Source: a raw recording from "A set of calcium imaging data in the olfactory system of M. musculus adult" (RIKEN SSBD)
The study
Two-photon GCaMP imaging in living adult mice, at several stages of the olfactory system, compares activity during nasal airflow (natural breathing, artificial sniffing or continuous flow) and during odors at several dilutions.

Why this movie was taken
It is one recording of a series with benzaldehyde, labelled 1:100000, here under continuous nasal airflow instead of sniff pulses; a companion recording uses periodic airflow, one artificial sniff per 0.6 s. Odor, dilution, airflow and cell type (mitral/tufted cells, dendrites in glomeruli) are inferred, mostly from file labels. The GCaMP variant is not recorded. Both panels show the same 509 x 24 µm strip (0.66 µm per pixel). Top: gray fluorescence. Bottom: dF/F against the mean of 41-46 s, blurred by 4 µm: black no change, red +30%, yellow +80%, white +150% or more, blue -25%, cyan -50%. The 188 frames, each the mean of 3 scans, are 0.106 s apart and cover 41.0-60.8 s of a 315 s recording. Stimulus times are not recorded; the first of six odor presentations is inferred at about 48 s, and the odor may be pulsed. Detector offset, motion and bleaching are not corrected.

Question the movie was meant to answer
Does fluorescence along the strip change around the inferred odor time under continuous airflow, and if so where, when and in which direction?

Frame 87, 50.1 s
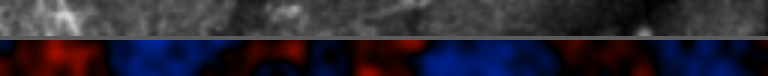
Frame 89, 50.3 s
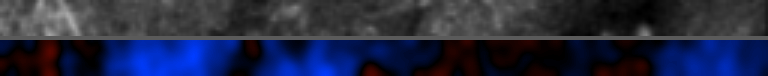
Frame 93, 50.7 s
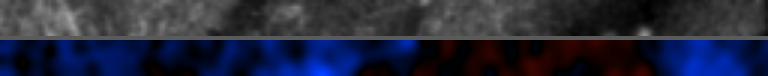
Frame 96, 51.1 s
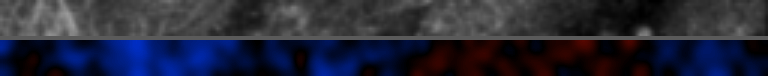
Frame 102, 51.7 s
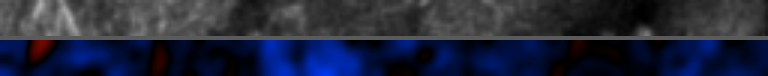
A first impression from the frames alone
Calcium undershoot and seconds-long deficit confined to the glomeruli that burst. Seen: right after the second burst the strongly excited patches fall to about -12 to -19%, and their averages stay several percent low for seconds (least persistently far right), while the neighbor and dark zone average near reference. Established: dendritic calcium can fall below baseline only if baseline activity held it up. Inference: airflow-driven or intrinsic tonic activity is silenced by each glomerulus's own feedback (presynaptic inhibition, periglomerular inhibition, afterhyperpolarization, or adaptation of airflow-sensitive receptors). Activity-dependent bleaching and slight axial drift remain rivals. Single later dips are nearly as deep, so the mean is the stronger evidence.

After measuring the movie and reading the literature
Smell bursts leave some glomeruli quieter for seconds
After a brief odor burst in one strip of a mouse olfactory bulb, three strongly excited patches dipped below their resting calcium signal for seconds in both recordings, and in the recording with artificial sniffs they also temporarily responded less to each puff of air.

Mitral and tufted cell dendrites in glomeruli carry ongoing activity, some driven by air moving through the nose. Does a brief odor response leave it reduced where the odor acted?

First, what is missing. There were no odor-free trials, blockers, electrical recordings or later presentations, and axial focus cannot be measured. Silencing and its cause are therefore inferred.

The fall itself is seen in 3 of 3 named patches in 2 of 2 movies, all from one strip with one presentation per movie. Under continuous airflow the patches averaged 7-9% below baseline just after the burst and 3.5-6.5% below to 55 s, outside the range of sham windows before odor. Under periodic airflow the fall is deeper, to -20% in the left patch.

'Confined' is too strong. The bright process at left also stayed low, the dark zone and the left edge fell slightly beyond their sham range in the main movie, and middle-left was drifting down before odor. 'Glomeruli that burst' is too broad as well: in the periodic movie the neighbor burst to +107% and showed no deficit.

The periodic movie offers one test of whether activity or merely light was lost. If light were lost uniformly, the sniff ripple would shrink by the same fraction as the mean. In the three patches it fell to 0.55, 0.25 and 0.54 of its earlier size, more than the mean even after removing the largest plausible black level. This is 3 of 6 regions that burst; one more is borderline, and the left process and the neighbor do not show it. The ripple returned to 0.88, 0.60 and 1.02 by 57-61 s. The continuous movie does not add support: its fluctuations did not consistently fall.

Averaging three scans, smoothing and a fixed baseline window cannot by themselves make a patch-specific fall that repeats in another recording. The black level does change its size, smoothing spreads light into the gap, and the 20-s excerpt cuts off recovery. Lateral motion was negligible. Chemistry of the indicator in active structures could mimic reduced ripple and remains the strongest rival; bleaching, focus and blood absorption are less likely as main causes.

Suppression of odor-excited mitral/tufted glomeruli for seconds after odor is already in print (PMC13066794). What is left as possibly new is the loss of sniff-locked signal in the same patches. The source paper could not be found, and may plot it. Averaging all six presentations beside odor-free trials is the next test.

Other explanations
1. Bleaching (about 4% as main cause). For: the fall is where the burst was; middle-left recovers incompletely. Against: left and far right largely recover, and the periodic neighbor burst without deficit.
2. Axial focus or drift (about 5%). For: not corrected; axial shift is not measurable here; 1-2% field-wide fall in the main movie. Against: lateral shift near zero, and same pattern in two movies.
3. Blood absorption after local activation (about 8% as main cause, possibly a few percent of the slow part). For: patch-specific, slow; the left process scales like a pure optical loss. Against: the dip is deepest as the burst ends, and modulation falls more than the mean.
4. Activity-driven acidification or other indicator chemistry (about 10%). For: confined to active structures, slow, recovers, can lower calcium affinity and so modulation. Against: the periodic neighbor burst without it.
5. Slow baseline drift or chance (about 3%, more for middle-left's late part). Against: sham windows and repeat.
Lateral inhibition, still-clearing odor and feedback within a glomerulus are versions of the main explanation and are not separated.

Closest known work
Nearest: PMC13066794 (opened), iScience 2026, awake Thy1-GCaMP6f mice, mitral/tufted dendrites in glomeruli, two-photon. Same: glomeruli excited by odor are suppressed after it ends, for seconds. Differs: 5-s odors, awake, population vectors; my term search for sniff, respiration and airflow found no test of sniff-locked modulation. Left as new: the loss of sniff-locked signal beyond the mean fall, in 3 patches of one movie.
PMC13116878 (opened in part): basal glomerular activity comes partly from receptor-cell spiking and airflow. No post-odor deficit in the part read.
PMC7198493 (opened by passages): receptor neurons lacking OMP are silenced after burst firing by odor or mechanical puffs. A possible mechanism; differs as slices and mainly knockouts.
PMC4585128 (abstract only): habituation of glomerular odor responses after 30-s odor reflects reduced peripheral input; not airflow-driven baseline.
PMC7378796 (abstract only): sniff-locking of receptor and projection neurons.
PMC5719977 (term search in paper, no match); PMC4672005, PMC8275716 and PMC6175855, by passages: no matching undershoot found.

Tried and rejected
- Gray values as the main measure: kept as a check, because the unknown black level inflates percentages.
- Exponential recovery fits: usable only for far right, about 3 s in both movies; elsewhere poorly constrained or longer than the record.
- A first registration failed on a library option and was redone.
- Fluctuation size in the continuous movie: no consistent fall (left 3.7, 3.8 to 4.1, 5.8; middle-left 5.4, 3.5 to 2.9, 3.7). Against, or at least not for, the reading.
- Rhythm in the continuous movie before odor: no dominant frequency.
- 'Deficit simply proportional to burst': rho -0.89 across 24-px bins, but bins are not independent and the neighbor breaks the rule.
- My earlier statement that any optical loss is excluded: narrowed to a uniform one, after a check.

